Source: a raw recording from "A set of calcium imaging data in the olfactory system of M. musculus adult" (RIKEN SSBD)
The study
In vivo two-photon GCaMP imaging of sensory neuron cell bodies, their axon terminals in glomeruli, and mitral/tufted (M/T) cells, comparing activity during nasal airflow and during odors at several dilutions.

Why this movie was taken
It is one trial of a concentration series with butyric acid and 'Hex' (hexanoic acid or hexanal; the label does not say which). This trial is Hex 1:900, read from the file label. The mouse is alive and tracheotomized, with artificial sniffing at one cycle per 0.6 s (inferred). GCaMP3 reports calcium in M/T cells (dendrites in glomeruli, inferred). Both panels show the same 497 x 24 µm strip, 0.66 µm per displayed pixel. Top: gray fluorescence, fixed contrast, lightly smoothed. Bottom: dF/F against the mean of 48-53 s, blurred 4 µm: black no change, red +30%, yellow +80%, white +150% or more, blue -25%, cyan -50%. The 208 frames, each the mean of 3 scans, are 0.106 s apart and cover 48.0-69.8 s of a 73 s recording. Stimulus times are not recorded; odor onset near 55 s is only inferred from other trials. Motion and bleaching are uncorrected; detector offset is not subtracted.

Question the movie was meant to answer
Does M/T-cell calcium change during this odor at this dilution and, if so, where, when and in which direction?

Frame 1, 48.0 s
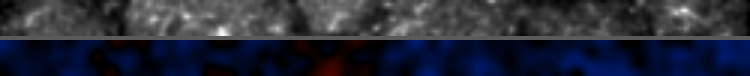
Mitral and tufted cells, the output neurons of the olfactory bulb, are at rest here apart from whatever the airflow itself drives. Each typically sends one apical dendrite into a single glomerulus, where its tuft receives glutamate from sensory axons that all express the same odorant receptor. Periglomerular and short-axon cells inhibit both the axon terminals and the tufts, so an odor can raise or lower M/T calcium, and neighboring glomeruli can respond differently. GCaMP3 probably reports calcium in these tufts: the mottled neuropil forms patches up to roughly 100 µm wide, about the size of mouse glomeruli, separated by dim gaps that may be periglomerular cell layers or vessels.

Air drawn through the nose every 0.6 s can itself excite sensory neurons, some of which are mechanosensitive in other work, so "rest" may include sniff-locked activity. Hex at 1:900 will test whether odor adds to, suppresses or reshapes it.

Now, most tufts sit slightly below their own 48-53 s mean, with one small patch modestly above it near mid-strip. This could be a trough between sniffs, but a slight focus shift or noise would look similar, and one frame cannot separate them. Bright resting spots reflect indicator content as well as calcium, so they do not identify active cells.

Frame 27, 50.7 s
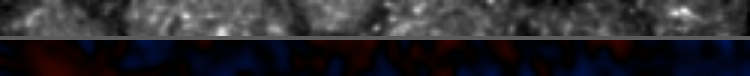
M/T tufts are already being driven sniff by sniff before the inferred odor onset. Calcium in nearly every glomerulus peaks at about 48.2, 48.7, 49.4, 50.0 and 50.6 s, a steady 0.6 s cycle that matches the artificial airflow. The right-end glomerulus swings most, between about -9% and +10% averaged over its area; the left half swings by about 5% either way. In other work, sensory axons and M/T cells also lock to sniffs without odor, partly through mechanosensation [PMC7378796].

Glomeruli keep slightly different timing. The left end and the mid-strip patch peak a little later than the right half, so now, as the right half falls, these two are still at or just above their means. Different receptor input or local inhibition could set these phases. A focus shift would move all glomeruli together, and the tissue hardly moves sideways with the cycle, so calcium is the likelier source. The mid-strip patch also drifts slowly down from its level at 48.2 s. Any odor effect must exceed or reshape this rhythm.

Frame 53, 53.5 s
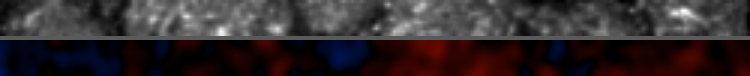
M/T tufts keep following the airflow, now through four more complete cycles. Calcium peaks across most of the strip at about 51.2, 51.8, 52.3 and 52.9 s, with troughs at 51.5, 52.1, 52.7 and 53.3 s. The strip-wide dips are therefore the regular gaps between sniffs, when sensory input pauses, rather than separate inhibitory events. The right-end glomerulus again swings most and has strengthened slightly, its peaks rising from about +8% to +12%.

Now the next sniff is driving the glomerulus just right of mid-strip and the right end, while the mid-strip patch and left end, which usually peak later, are still below their means. Those two also have the weakest rhythm, as weaker sensory drive or stronger local inhibition could produce. The right-half glomeruli still peak together. With no change in timing and no glomerulus leaving the common rhythm, this is best read as airflow-driven baseline.

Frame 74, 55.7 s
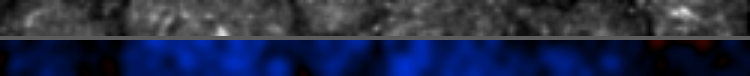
M/T tufts leave the common airflow rhythm at about 55.1-55.2 s, probably because Hex has arrived. Until then nothing is new: the strip peaks at 54.2 and 54.7 s as on earlier sniffs, and the right end reaches its usual +10-11%. On the next sniff the right-end glomerulus rises to about +22% at 55.4 s, double its earlier peaks, and returns to its mean by now. The broad left patch and its mid-strip neighbor skip that peak and sink to about -12% and -9%. The other right-half glomeruli barely reach their means and also fall.

In trials of this series with butyric acid the break comes at the same time, but the mid-strip glomerulus is strongly excited instead. That makes odor a better explanation than drift or bleaching. The lowered glomeruli have lost their sniff peak, so they probably receive less airflow-driven glutamate, perhaps because periglomerular cells inhibit the sensory axon terminals. In other work, suppressed M/T calcium usually goes with reduced glutamate input [PMC8059884].

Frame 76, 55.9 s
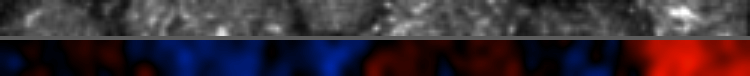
M/T tufts in the right-end glomerulus are being driven again, as strongly as on the last sniff: calcium climbs from just below its mean to about +23% in about 0.2 s, across the visible glomerulus. The rise stops near the dim gap bordering it, as expected if sensory axons carrying one receptor type release glutamate onto that glomerulus's tufts.

The rise comes about 0.5 s after the 55.4 s peak, close to one sniff, so airflow is pacing it. Both peaks are about twice the size of those before 55 s, so Hex is probably adding to the airflow drive on each inhalation.

The glomerulus just right of mid-strip recovers from about -12% to weakly above its mean, while the broad left patch and its mid-strip neighbor stay low. The near-strip-wide decrease was therefore partly transient. Lasting suppression now looks plausible mainly in these two, perhaps through periglomerular inhibition of their sensory input. A uniform brightness change cannot explain the opposite signs.

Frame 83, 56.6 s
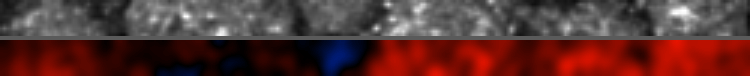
M/T tufts in the right-end glomerulus are now being driven more strongly on every sniff. Calcium stays above +20% until 56.0 s, falls almost to its mean by 56.3 s and is back near +25% at 56.5 s. With the 55.4 and 55.9 s peaks, this makes three in a row, all about twice the airflow-driven peaks before 55 s.

The drive is also spreading. The other right-half glomeruli rise to about +10% at 56.0 s and +19% at 56.6 s, and the left end joins at about +12%. The right-half glomeruli now peak roughly 0.1 s after the right end, although before 55 s they peaked together, so Hex has changed their timing; weaker or slower receptor input could do this. The fall over about 0.3 s is compatible with GCaMP3, which loses calcium with a half-time near 0.13 s at 37 °C in solution [PMC4630588].

The broad left patch climbs back to about its mean by 56.6 s, weakening my earlier case for lasting suppression there. Only its mid-strip neighbor stays low throughout, as reduced sensory input or local inhibition could produce.

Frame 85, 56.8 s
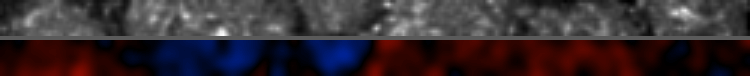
M/T tufts are now in the falling phase of a sniff cycle, and the right-end glomerulus leads it. Its calcium drops from about +21% to its mean in 0.2 s, reaching a trough about one airflow cycle after the last one at 56.3 s. The other right-half glomeruli fall later, staying near +15% at 56.7 s and still weakly raised now. They also peaked later, so input through different receptors probably arrives, or is shaped locally, with different timing. A uniform focus shift would not produce this order.

The broad left patch dips again, to about -4%, after touching its mean at 56.6 s. It is following the sniff rhythm on a slightly lowered level, as weaker airflow-driven input or tonic periglomerular inhibition could produce. Its mid-strip neighbor stays low and dips slightly further, to about -8%, with much smaller sniff swings than before 55 s. The left end remains raised at about +8%.

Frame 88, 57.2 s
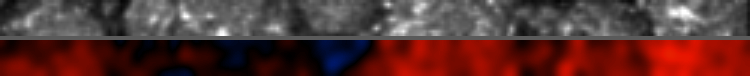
M/T tufts in the right-end glomerulus take up the next sniff's drive, again ahead of their neighbors. Calcium stays near its mean at 57.0 s, climbs to about +17% at 57.1 s and +24% by 57.2 s, about 0.6 s after the last peak. The other right-half glomeruli, still falling until 57.0 s, rise only slightly at 57.1 s, then jump to about +14-18%. This repeated lag of about 0.1 s, absent before 55 s, fits odor-dependent differences in input strength or latency better than a focus shift.

The right end has now given four enlarged peaks in a row, and the wider right-half rise has recurred. Airflow sets the rhythm, while the added height and changed timing point to odor.

The broad left patch returns only to about its mean as the others peak, supporting sniff modulation on a lowered level. Its mid-strip neighbor stays below its mean, but over a smaller area. Excitatory input may partly offset inhibition there.

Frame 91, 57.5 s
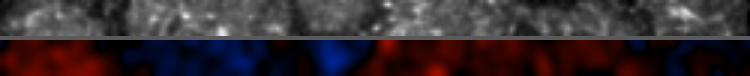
M/T tufts relax in sequence from this sniff's drive, with the right-end glomerulus again leading. Its calcium falls from about +24% at 57.2 s to its mean by 57.5 s, roughly one airflow cycle after its previous trough. The glomerulus just right of mid-strip instead peaks at 57.3 s, near +23%, and is still weakly raised now. The left-end glomerulus strengthens, peaking near +18% at 57.3-57.4 s and keeping about +10%; each of its last three peaks has been larger, so sensory input or tuft calcium is building there slowly. This staggered order, now spanning both ends of the strip, fits receptor-specific input timing better than one focus shift.

The broad left patch, near its mean at 57.2-57.4 s, drops back to about -4%. Its mid-strip neighbor never rises with the glomeruli around it and deepens slightly, to about -7% on average and -12% in its core. Weak sensory input, or inhibition outweighing it, could explain both. These decreases began only at about 55.1 s, so slow drift is a poor explanation.

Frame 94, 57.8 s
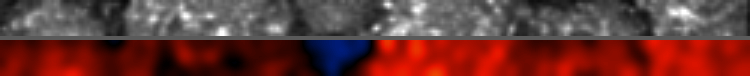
M/T tufts take another sniff-paced drive, the fifth enlarged one in a row at the right end, and now wider. The right-end glomerulus again leads, from its mean at 57.5 s to about +22-23% at 57.7-57.8 s, no larger than before. The glomerulus just right of mid-strip follows about 0.1 s later and reaches about +26%, its strongest rise so far. Its peaks have grown over the last sniffs, from about +10% to +19%, +23% and now +26%, and each rise begins from a higher trough, so calcium from successive sniffs is probably summing there, or its odor input is growing.

The broad left patch goes from about -4% at 57.5-57.6 s to about +8% now, weakening my reading of a lowered level there: its rhythm now crosses its mean. Only its mid-strip neighbor stays low, at about -6%, sharply bounded while every other glomerulus rises. That contrast argues against uniform drift and favors a local cause, such as inhibition of its tufts or sensory terminals.

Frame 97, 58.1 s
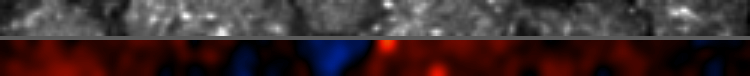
M/T tufts relax from this sniff's drive in the same order as before. Calcium in the right-end glomerulus steps down from about +23% at 57.8 s to its mean now, 0.6 s after its last trough. The glomerulus just right of mid-strip holds its peak, about +27%, until 57.9 s, and the left end peaks then; both remain about +10% raised. Their residual calcium may sum with the next sniff's input.

Two spots about 10 µm wide in the glomerulus right of mid-strip stay near +25-30% as the tuft neuropil around them falls. They lie over bright structures, perhaps dendritic branches with larger or slower calcium signals, although slight motion of bright structures could mimic this.

The broad left patch falls only to just above its mean, with small areas just below, not to the lower levels of earlier troughs. Excitation may now be offsetting suppression there. Only its mid-strip neighbor stays low, still sharply bounded, at about -7%, consistent with sustained local inhibition or reduced sensory input.

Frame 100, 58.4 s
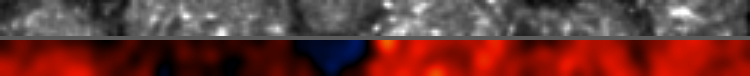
M/T tufts take the next sniff's drive, and the right-end glomerulus leads again. Its calcium climbs from its mean at 58.1 s to about +25% at 58.3 s, 0.6 s after its last peak. The left end and the other right-half glomeruli are still rising then, and reach roughly +18-25% only now. The lag persists, but this sixth enlarged right-end peak is about as high as the others, so calcium there is not accumulating from sniff to sniff. The glomerulus right of mid-strip has also stopped growing.

The two small spots right of mid-strip stay raised through the trough and now exceed +30%, in the same places. That favors dendritic branches with larger or slower signals, though recurring motion could do this too.

The mid-strip neighbor shows only a faint rhythm, easing from about -8% to -4% as the others rise, with its borders largely kept. Weak sniff-paced excitation under sustained inhibition would fit. The broad left patch reaches about +6%.

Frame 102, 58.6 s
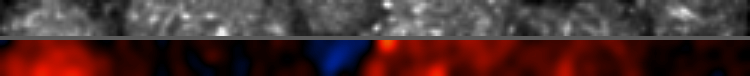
M/T tufts fall from this sniff's drive one glomerulus at a time, and the two ends of the strip are now clearly out of step. Calcium in the right-end glomerulus drops from about +22% to +12% at 58.5 s and close to its mean now, about 0.5 s after its last trough. The glomerulus just right of mid-strip holds near +24% until 58.5 s, then falls to roughly +15%. The left end is still near its peak of about +20%, so its tufts probably receive later or longer-lasting sensory input, or are less quickly curbed by local inhibition. The left end was slightly late before odor too, but the gap has widened. A single focus shift could not hold one end up while the other empties.

The two small spots right of mid-strip again outlast the surrounding neuropil, near +30%.

The mid-strip neighbor sinks from about -4% back to -7%, so its easing was brief and sniff-paced, on a lowered level that local inhibition or weak sensory input could maintain. The broad left patch returns to about +2%.

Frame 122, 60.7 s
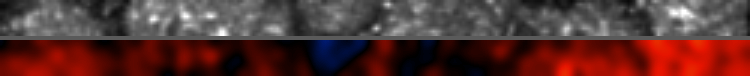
M/T tufts keep following the sniff rhythm while glomeruli adapt differently. The right-end glomerulus holds steady: it peaks near 59.0, 59.6, 60.1 and 60.7 s at about +20-26%, returning to its mean between. The glomerulus just right of mid-strip fades instead, its peaks falling from about +21% at 59.1 s to +16% at 59.7 s and +13% at 60.2 s, with troughs back at its mean. Its two small spots weaken with it from about 59.8 s. Sensory adaptation or growing local inhibition could cause this; bleaching or drift would not spare the neighbors. The next glomerulus to the right keeps reaching about +16-22%.

The left end never empties, staying at roughly +9-27%, as longer-lasting sensory input could produce. The broad left patch swings between just above its mean and about +13%, so its earlier suppression is gone. Its mid-strip neighbor still lies below its mean but is easing, from about -7% to -3%. That decrease, now lasting about 5 s with stable borders, favors a local cause, such as inhibition, over general drift.

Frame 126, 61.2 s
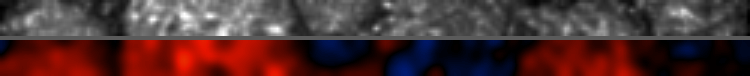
M/T activity is shifting between glomeruli as the right-end glomerulus misses its usual sniff response. Its calcium falls from the 60.7 s peak to about its mean by 61.1 s, as after earlier sniffs, but is still there now, when the next sniff should have lifted it to near +20%. The broad left patch instead climbs from about +10-12% to +21%, its strongest rise so far, and the left end and the glomerulus next to the right end are rising too. So airflow continues, but the early odor drive to the right end appears to be failing, as it would if Hex were being withdrawn. Stimulus times are not recorded, but trials with butyric acid also change state at about 61 s.

The broad left patch, having begun low, may be released from inhibition or show slow input building up. The glomerulus just right of mid-strip answers this sniff with only about +7% at 60.8 s, then slips to about -3%, continuing its decline. The mid-strip neighbor eases to its mean at 60.8 s and dips slightly again, its suppression nearly gone.

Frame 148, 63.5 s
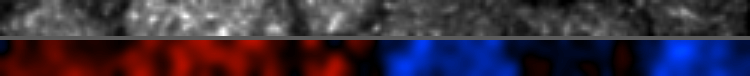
M/T activity reverses across the strip: the right-end glomerulus and the one just right of mid-strip fall below rest, while those that began low are raised. The right end manages one late, weak peak of about +13% at 61.4 s, then only returns to about its mean or just below on each sniff, with troughs near -17%. The glomerulus just right of mid-strip gives peaks of about +8% until 62.0 s, then sinks to about -14% now. The glomerulus between these two rises to about +26% at 61.4 and 62.0 s before relaxing, and the left end reaches about +31% at 61.4 s, its highest. Broad tilt of focus would not produce this alternation.

The broad left patch reaches +30-36% at 61.9-62.3 s, its strongest rise, and eases to about +13%. Its mid-strip neighbor crosses its mean by 61.9 s, peaks near +14% and stays about +9% raised, ending its suppression.

Odor withdrawal, with rebound from inhibition in some glomeruli and post-excitatory suppression in others, could explain all this. In butyric acid trials, glomeruli reverse at about the same time, but the one right of mid-strip rises and the mid-strip one falls, so the direction depends on odor.

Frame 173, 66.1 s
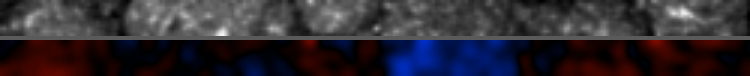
M/T tufts across most of the strip return to an airflow-paced baseline, while one glomerulus stays suppressed. The broad left patch subsides from about +13% to near its mean by about 64.1 s, and its mid-strip neighbor loses its rise by 64.0 s. If odor has ended, fading rebound would fit; decaying late excitation is an alternative.

The right end follows every sniff, peaking at about 63.7, 64.3, 65.0, 65.6 and 66.1 s. Its peaks climb from its mean to about +2-7%, and its troughs ease from -16% to about -10%. Airflow-driven sensory input therefore continues, and the low at 63.5 s was partly a sniff trough on a depressed level that is now recovering.

The glomerulus just right of mid-strip instead stays between about -9% and -17%, with a sharp border and sniff swings less than half as large as before odor. With the right end recovering, a lasting focal tilt is unlikely. Adapted sensory axons, prolonged inhibition or M/T after-hyperpolarization could keep its calcium low; the shrunken sniff response suggests that airflow input is reaching its tufts less effectively.

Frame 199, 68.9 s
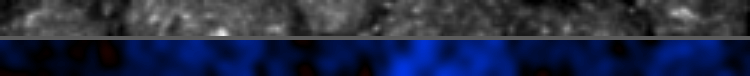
M/T tufts across most of the strip are back to airflow-driven swings around rest. The right-end glomerulus peaks on every sniff, at 66.7, 67.3, 67.9 and 68.5 s, reaching about +6-9%, close to its size before odor and well below its odor-time peaks. Now is simply another trough. The strip-wide lows at 66.5, 67.1, 67.7, 68.3 and 68.9 s are the regular gaps between sniffs, so none needs new inhibition, and bleaching cannot explain lows that recover within 0.3 s. The right-half glomeruli again peak nearly together with the right end, much as before odor.

The glomerulus just right of mid-strip recovers part of its sniff response, swinging between about -5% and -15%, but on a level still about 10% below its mean. Its persistent offset suggests slow recovery from adaptation or inhibition, with airflow input again reaching its tufts. The broad left patch drifts slightly below its mean.

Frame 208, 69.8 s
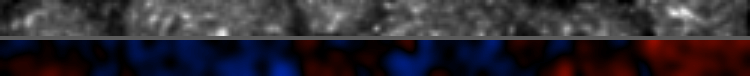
M/T tufts still follow the airflow with nearly the timing they had before odor. The right-end glomerulus has lows at 68.9 and 69.5 s and rises to about +8% at 69.1-69.2 s and again at 69.7-69.8 s. The left end peaks about 0.1 s later, near +11% at 69.2-69.3 s, but has barely begun to answer the last sniff. It lagged before odor too, so this lag is probably set by airflow-driven input and local circuitry, whereas the lag of the right-half glomeruli appeared only with the odor.

The glomerulus just right of mid-strip swings between about -12% and -4%, so its suppression is easing but not gone. The broad left patch is also slightly low, at about -3 to -10%; slow inhibition, bleaching or drift could each contribute there.

Overall, Hex probably about doubled the sniff-paced excitation at the right end, recruited its right-half neighbors with a delay, and silenced most of the mid-strip rhythm. After about 61 s came late excitation in the left half and prolonged suppression right of mid-strip. Stimulus times are still missing, but the sharp start and the different pattern with butyric acid favor odor as the cause.

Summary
Mitral and tufted (M/T) cells send apical dendrites into glomeruli, where sensory axons sharing one receptor excite them and periglomerular cells inhibit them. GCaMP3 probably reports calcium in these tufts.

From 48 to 55 s, tufts in every glomerulus followed the airflow every 0.6 s, strongest at the right end (peaks about +5-12%, averaged over the glomerulus). At about 55.1-55.2 s the pattern broke. The right end's peaks doubled to about +20-26% and stayed so until 60.7 s. The other right-half glomeruli joined by 56.6 s, about 0.1 s behind it, and the left end built up slowly. The mid-strip glomerulus lost most of its rhythm and stayed about 5-10% low, easing towards its mean by 60.8 s.

At about 61.2 s the right end missed its usual response and activity shifted. The left end peaked at 61.4 s (+31%), and the broad left patch, low around 55-57.5 s, rose to about +30-36% at 61.9-62.3 s and subsided by about 64 s. The glomerulus just right of mid-strip, which peaked near +27% at 57.9 s, faded, fell to about -14% by 63.5 s and was only partly recovered at 69.8 s. Elsewhere the airflow rhythm returned nearly to its earlier size and timing.

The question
Yes: M/T calcium changes during the inferred odor period, in both directions and by glomerulus. Excitation is strongest at the right end from 55.4 to 60.7 s, with the right-half glomeruli and left end following. The mid-strip glomerulus decreases over most of that time. After about 61 s the left half is raised, while the right end falls briefly and the glomerulus right of mid-strip stays low.

Attribution to Hex is probable though stimulus times are missing. In trials with butyric acid the breaks come at about the same times, near 55 and 61 s, but the mid-strip glomerulus is strongly excited and the one right of it is lowered, then raised afterwards: a mirror image. Motion is unlikely to explain the pattern: sideways movement is tiny, neighbors change in opposite directions, and the falls fit GCaMP3 kinetics [PMC4630588]. Focus movement was not measured. Hex at 1:100 and 1:2700 gives much the same pattern, so dilution matters little here over this range, with one trial each.

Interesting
1. Hex changes timing as well as size. Before odor the right-half glomeruli peak together; during it they lag the right end by about 0.1 s, and the lag largely disappears afterwards. The left end lags even without odor. Fairly sure of the shift, unsure whether sensory input or local circuits cause it; test with recorded airflow, faster scanning and axon-terminal imaging.

2. One glomerulus switches from excitation (57.9 s) to a decrease that lasts from about 62.5 s to the end, with a shrunken sniff response, while its neighbors recover. Its peaks were already fading from 58.4 s. Sensory adaptation, prolonged inhibition or M/T after-hyperpolarization could explain this. Sure of the switch, unsure of the cause; test by imaging axon terminals and blocking GABA receptors.

3. The mid-strip glomerulus, excited by butyric acid, loses its airflow rhythm under Hex. In other work suppressed M/T calcium usually accompanies reduced glutamate input [PMC8059884], so inhibition of the sensory terminals is a good candidate; glutamate imaging there would test it. The left patch's late rise could be rebound after odor ends or slow input; varying odor duration would separate them, since rebound should follow offset.

